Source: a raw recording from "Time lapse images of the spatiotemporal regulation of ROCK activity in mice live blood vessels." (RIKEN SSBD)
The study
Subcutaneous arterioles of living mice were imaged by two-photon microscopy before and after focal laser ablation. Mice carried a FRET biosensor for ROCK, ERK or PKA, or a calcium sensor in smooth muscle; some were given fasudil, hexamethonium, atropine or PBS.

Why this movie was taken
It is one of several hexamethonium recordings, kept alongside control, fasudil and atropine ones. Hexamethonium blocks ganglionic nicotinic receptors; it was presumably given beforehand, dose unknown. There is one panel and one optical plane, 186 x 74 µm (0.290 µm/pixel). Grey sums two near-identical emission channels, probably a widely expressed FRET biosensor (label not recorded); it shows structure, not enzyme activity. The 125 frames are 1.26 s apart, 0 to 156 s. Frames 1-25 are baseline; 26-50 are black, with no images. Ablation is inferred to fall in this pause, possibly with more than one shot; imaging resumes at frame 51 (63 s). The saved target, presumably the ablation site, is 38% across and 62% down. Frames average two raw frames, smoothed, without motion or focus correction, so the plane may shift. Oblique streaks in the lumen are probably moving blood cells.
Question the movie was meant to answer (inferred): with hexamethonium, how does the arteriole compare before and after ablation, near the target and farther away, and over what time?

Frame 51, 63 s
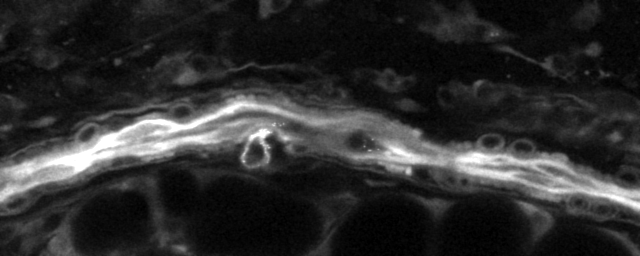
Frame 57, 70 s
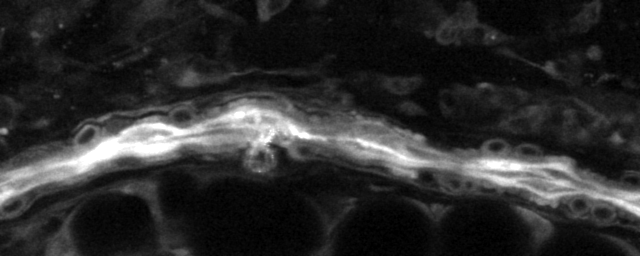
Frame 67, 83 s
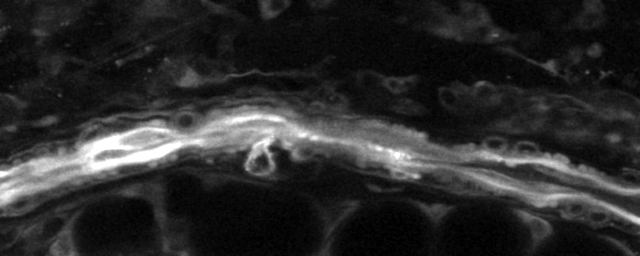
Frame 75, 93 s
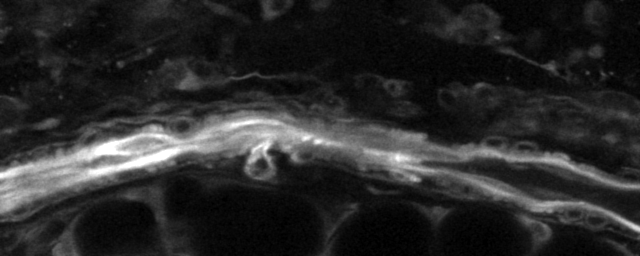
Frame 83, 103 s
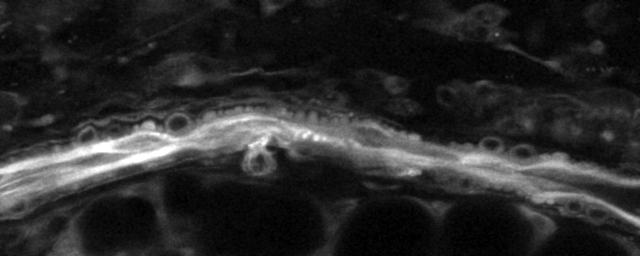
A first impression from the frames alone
A lens-shaped compartment in the wall outlasts reopening, leaving a double contour absent at baseline. At baseline this wall is one thick bright line. From 63 s a grey lens bounded by two bright lines lies there. After the lumen springs open at 130 s the inner line stays lifted off the outer one, and a slender grey lens, roughly 2-3 µm thick by eye, is still present at 156 s, whereas the folds elsewhere in this segment have flattened. The notes do not explain it. Inference: it could be endothelium lifted off the muscle (a subendothelial blister or fluid), muscle that has stayed thickened, or a fold stuck to itself. If the lining has lifted away from the wound, injury or extreme folding may damage the wall in a segment that otherwise looks recovered. A lengthwise fold crossing the plane is the main ordinary explanation.

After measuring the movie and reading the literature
A wall "blister" is probably a cell nucleus
The lens-shaped pocket left in this vessel wall after spasm is real, but a thin part of it is already visible beforehand and a matching pocket exists in another vessel's uninjured wall, so it is probably a lining cell fattened around its nucleus rather than damage, although no label proves this.

What the lens is made of cannot be tested here: there is one plane and no nuclear, endothelial or plasma label. What follows rests on one lens in this vessel and one measured sibling.

When this arteriole reopens at about 130 s, one stretch of wall keeps a slender grey lens between two bright lines. It is real: at least half its columns are double in 22 of 22 frames, and it is 17-19 µm long in 21 of 22. Its lines are at most 3.3 µm apart, falling to about 2.5.

The claim that it was absent beforehand is half right. Over its left third the wall is already double in 18 of 25 baseline frames; over the rest it is double in none of 25, being only a thicker single band. Smoothing could hide a thin gap: a little extra blur on the late frames cut detection from about 0.85 to 0.31-0.68. So the pocket became fatter, or came into better view, rather than plainly arising anew.

Nor did it outlast a full recovery. The lumen beside it reached 9.4 µm against 12-14 µm at baseline, and the lens was still thinning when the movie ended. Thickness and lumen run oppositely (rho -0.92), but both simply follow time, and the link vanishes after detrending (rho -0.13), so cause is not shown.

The strongest evidence against injury is sibling 200302_4b. There, intact wall holds a similar lens in 20 of 25 baseline frames and 54 of 54 later ones. Its thickness goes from 1.59 µm before, to 2.25 when narrow, to 1.88 as the lumen re-widens. Baseline lenses were also seen by eye in 7c and control 190209_3b: three of five movies in all, one measured.

The simplest reading is anatomy: an endothelial cell cut through its elongated nucleus, fattening as the circumference shrinks, about 70%. Muscle-like beads lie outside both lines. The nearest paper opened, PMC5112504, describes a cytoplasmic version of such a sensor and recognises endothelial cells by slender nuclei along an arteriole, but it does not follow spasm.

A fold crossing the plane (about 12%) or a plane shift (about 10%) remains possible. A fluid blister is unlikely (about 5%): the interior is several times brighter than the lumen, though blur weakens that point.

The record carries no paper text and the paper was not found. The practical lesson is modest: in these movies a double wall contour is not by itself evidence of a detached lining.

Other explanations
1. Lengthwise fold or oblique cut of the lining: about 12%. For: the closed vessel is deeply folded; a single plane cannot exclude it. Against: steady length and place for 26 s after reopening, and a similar lens in unconstricted 4b wall. Test needed, not possible: z-stack.
2. Plane shift bringing a pre-existing cell into view as the sole cause: about 10%, and a likely contributor. For: baseline splitting appears in only 18 of 25 frames and 0 of 25 at x 130-170. Against: total wall thickness is greater (4.8 against 3.5 µm) while the lumen is still narrow.
3. Subendothelial blister or lifted lining: about 5%. For: the wider part was not resolved before injury. Against: interior 65-78 versus lumen 16-21, though blur weakens this; thinning; a similar lens in uninjured wall. Test needed, not possible: plasma dye.
4. Still-thickened smooth muscle: about 3%. Muscle-like profiles are short beads outside the outer line, whereas the lens runs along the vessel.

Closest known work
Nearest opened: PMC5112504 (passages). Live mouse bladder, two-photon, ERK FRET biosensor; the NES sensor is cytoplasmic, and endothelial cells are identified by 'a slender nucleus along an arteriole'. Same: in vivo mouse, FRET sensor, arteriole, slender axial nuclei. Differs: bladder, nuclei seen with the nuclear sensor, no spasm. Left as new: only one such lens followed through spasm and reopening here and one in 4b.
PMC7383902 (passages): FRET intravital review; no arteriolar spasm or lens in passages read.
PMC4196583 (passages): cGMP FRET in mouse vessels; hard to assign signal to a vascular cell type; no lens in passages read.
PMC12428398 (passages): review naming longitudinal folds of the internal elastic lamina; no live reopening.
PMC4037567 (search opening only): arteriolar vasospasm review, not opened.
That endothelium thickens in constricted arterioles is from memory; searches 18, 24, 25, 28 found no matching open paper.

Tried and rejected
First script failed on import. Uncapped peak separation mixed in adventitial lines. The narrower range in a check then missed the widest columns of the main lens in early post frames (fraction 0.53 against 0.62-0.88). The wider range in a check recovered them but made the post control stretch impure (20 of 22 frames non-zero). Detrended lumen correlation was null. Line profiles through the closed vessel gave ambiguous peaks and were not used as thickness. Straightening failed at some columns near the wound. Sibling crops of 7c and 4c in a check missed a useful lens.

